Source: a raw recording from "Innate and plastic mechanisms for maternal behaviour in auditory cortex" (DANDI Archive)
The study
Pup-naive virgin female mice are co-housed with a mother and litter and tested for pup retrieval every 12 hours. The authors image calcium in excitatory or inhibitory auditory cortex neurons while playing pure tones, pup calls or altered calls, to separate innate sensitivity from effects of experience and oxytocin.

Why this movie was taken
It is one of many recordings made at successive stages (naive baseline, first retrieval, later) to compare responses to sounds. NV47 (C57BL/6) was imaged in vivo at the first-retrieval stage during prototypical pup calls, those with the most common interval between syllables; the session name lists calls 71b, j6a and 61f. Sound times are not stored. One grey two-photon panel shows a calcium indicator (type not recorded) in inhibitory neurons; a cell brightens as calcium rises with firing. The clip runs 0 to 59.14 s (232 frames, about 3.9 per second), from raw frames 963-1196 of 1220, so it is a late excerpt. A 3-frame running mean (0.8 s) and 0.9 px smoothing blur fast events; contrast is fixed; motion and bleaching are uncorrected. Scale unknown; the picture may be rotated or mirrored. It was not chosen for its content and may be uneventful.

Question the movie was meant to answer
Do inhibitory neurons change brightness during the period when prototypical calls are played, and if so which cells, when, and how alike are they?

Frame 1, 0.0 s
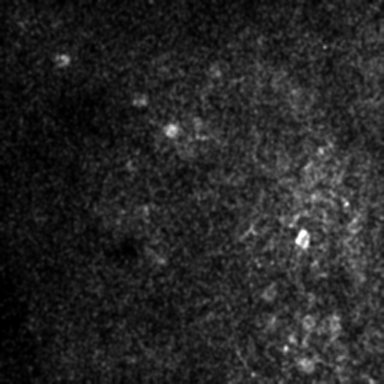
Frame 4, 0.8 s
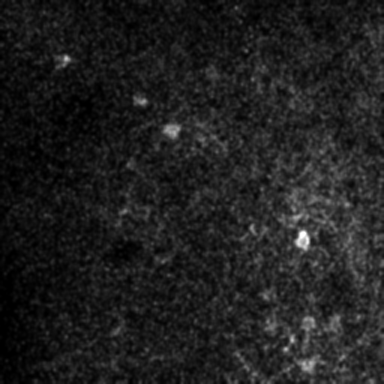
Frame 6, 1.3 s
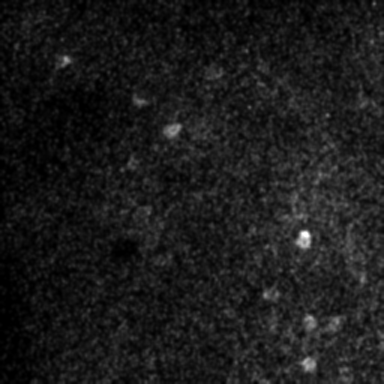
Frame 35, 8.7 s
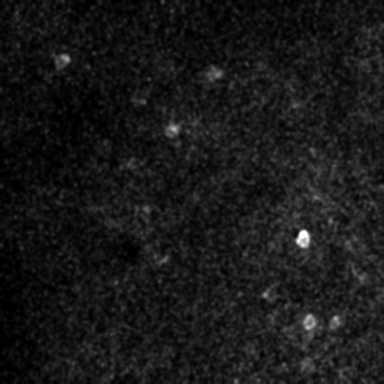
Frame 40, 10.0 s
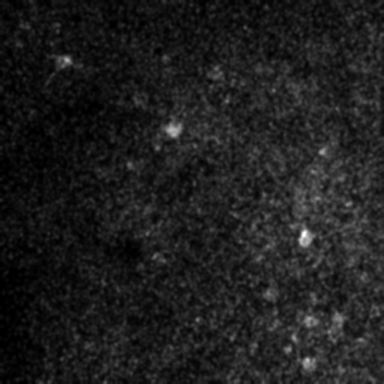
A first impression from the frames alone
Haze surges fall just after every multiple of 40 raw frames, so they mark either sound onset or the start of an acquisition block. Seen: haze peaks near 0, 10.5, 20.2, 30.8 and 41.2 s. Inference from the background: 234 raw frames became 232 after a 3-frame mean, so clip frame n is centred near raw frame 963+n. That puts the peaks near raw frames 964, 1005, 1043, 1084 and 1125, or 3-5 frames after 960, 1000, 1040, 1080 and 1120. The notes give the period but not this near-zero phase. If trials start at the block boundary, onset times can be recovered although none were stored. About 30 blocks fit in 1220 frames, which could be three calls played ten times (guess). The haze could then be an early sound response of inhibitory neurites, a sound-triggered twitch, or a focus or laser transient when scanning restarts. The isolated soma farthest from the cluster hardly brightens at these moments, which argues against a whole-field gain change.

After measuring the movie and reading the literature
Background glow keeps time with hidden sound playback
In recordings from mouse auditory cortex, the diffuse glow between labelled cells tends to surge on a fixed clock, about every 10 seconds in one mouse hearing calls and every 5 seconds in another hearing tones, which most likely marks the unrecorded moments when sounds were played.

The glow between the labelled cells of this auditory cortex surges and fades within about two seconds. The first reader asked whether surges just after multiples of 40 raw frames mark sound or the scanner. No sound log or silent recording exists here, so the cause is inferred.

The timing is real but not universal. Of six surges above 20 %, five fall 3-5 frames after a multiple of 40 and one, at 1117, does not; block 1160 is empty. 'Every multiple' is therefore too strong. Haze does not follow lateral displacement (r = 0.16).

Other recordings help unevenly. The same mouse with pitch-shifted calls repeats it in 5 of 5 blocks; its mixed-call session is weaker, 2 of 6 blocks. Together these two match the main clip's phase at p = 0.004. Call recordings from two other mice show 0 of 5 blocks each and jointly miss significance (p = 0.068). I make no claim for them.

The tone movie of one of those mice is the most informative. All nine of its surges sit at block starts, but blocks are 20 frames long; 8 of 11 complete blocks rise 46-104 % and 3 do not rise. A restart transient should neither change period with protocol nor skip blocks, while frequency-tuned responses would (inference). Clip processing is not the cause: short centred averaging cannot make such a period, and the locked peaks align in raw frames, not in clip frames.

A gain change is unlikely because somata do not scale with the haze. Excluding saturated pixels, fractional rises are smaller in somata than in surroundings for 8 of 8 tone somata, 8 of 8 pitch-shifted and 8 of 9 in the main clip, though only 5 of 8 in the mixed-call session. Those frames were chosen for high haze, which biases this comparison. Whether somata are truly quiet is less secure: after subtracting surroundings they fall in 8 of 8 and 6 of 8, but in just 5 of 9 and 2 of 8 in the other two.

I read the locked surges, in one mouse with calls and one with tones, as sound-evoked signal from tissue between somata (about 85 %). That it comes from inhibitory neurites is untested. Sound-triggered movement or arousal remains the main rival (PMC9905016). A single surge cannot date a sound, because off-phase surges occur.

Sound-evoked inhibition is the study's subject (record); the paper could not be opened. Interneuron neuropil bursts are known in striatum (PMC6338468). What remains is a useful trial clock for some archive files: a new case of a familiar thing.

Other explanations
Sound-triggered movement or arousal rather than hearing, about 8 %: still sound-locked. Haze-displacement r is from -0.05 to 0.30 across movies, but face and pupil were not filmed; PMC9905016 shows such movements explain sound-evoked activity in visual cortex.
Axial focus jump at block start, about 3 %: no locked lateral shift in the tone movie and somata do not follow the haze, but axial motion is not measured.
Laser, gain or restart transient, about 2 %: against, 3 of 11 tone blocks are empty, the period differs by protocol, and somata are not scaled with the background.
Chance or spontaneous events, about 2 %: they must explain the off-phase surges, but none of 9 tone peaks is off-phase.
Clip processing (3- or 5-frame mean, smoothing, fixed contrast, compression, excerpt): a short centred mean cannot create a 20- or 40-frame period. A codec or excerpt cycle would keep one phase counted from clip start, but the in-phase peaks sit at clip phases 0-2, 16-19 and 39 in three NV47 movies, aligning only in raw frames. Saturation was checked with unsaturated pixels. Excerpting limits each movie to 5-6 call blocks or 11 tone blocks.
Source of the glow (out-of-focus somata, off-target labelling): not excluded; it changes whose signal it is, not its timing.

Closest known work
Nearest, opened by passages: PMC6338468. GCaMP6s in striatal cholinergic interneurons gives synchronous neuropil bursts, attributed to their axodendritic arbors. Same: field-wide surges between labelled somata. Different: striatum, endoscope, freely moving, not sound. What is left as new is the recovery of a trial clock from the glow in these archive files.
PMC7331716 (opened by passages): two-photon mouse auditory cortex; neuropil is subtracted (factor 0.9) as contamination, not studied in the passages read.
PMC8387235 (opened by passages): photometry in virgin auditory cortex during co-housing; call responses grow before retrieval. Bulk signal, not inhibitory-labelled.
PMC9905016 (opened by passages): sound-evoked movements explain visual cortex activity; basis of the movement rival.
PMC5614559 (abstract only): tone tuning of thalamic axons in auditory cortex; excitatory input, not inhibitory.

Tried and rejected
First soma coordinates omitted the panel header; that table is discarded. A check crashed on tone trials; redone in checks. The call phase window did not fit the tones (rank 5 of 20); phases 0-5 fit equally at shifts 0 and 1. Not significant alone: 15981064 (block-roll p 0.067), NV33 calls (0.23), NV41 calls (0.67); 15980902 and 15981064 give other best periods (48.5 and 66.5 frames).
Bias: the soma comparisons use frames chosen because haze was high, which favours rings over somata; for 15981064 they include frame 559, which is off-phase (39). Whole-field gain and lateral motion were rejected as causes. Call identity per trial and the 3 x 10 design could not be tested.

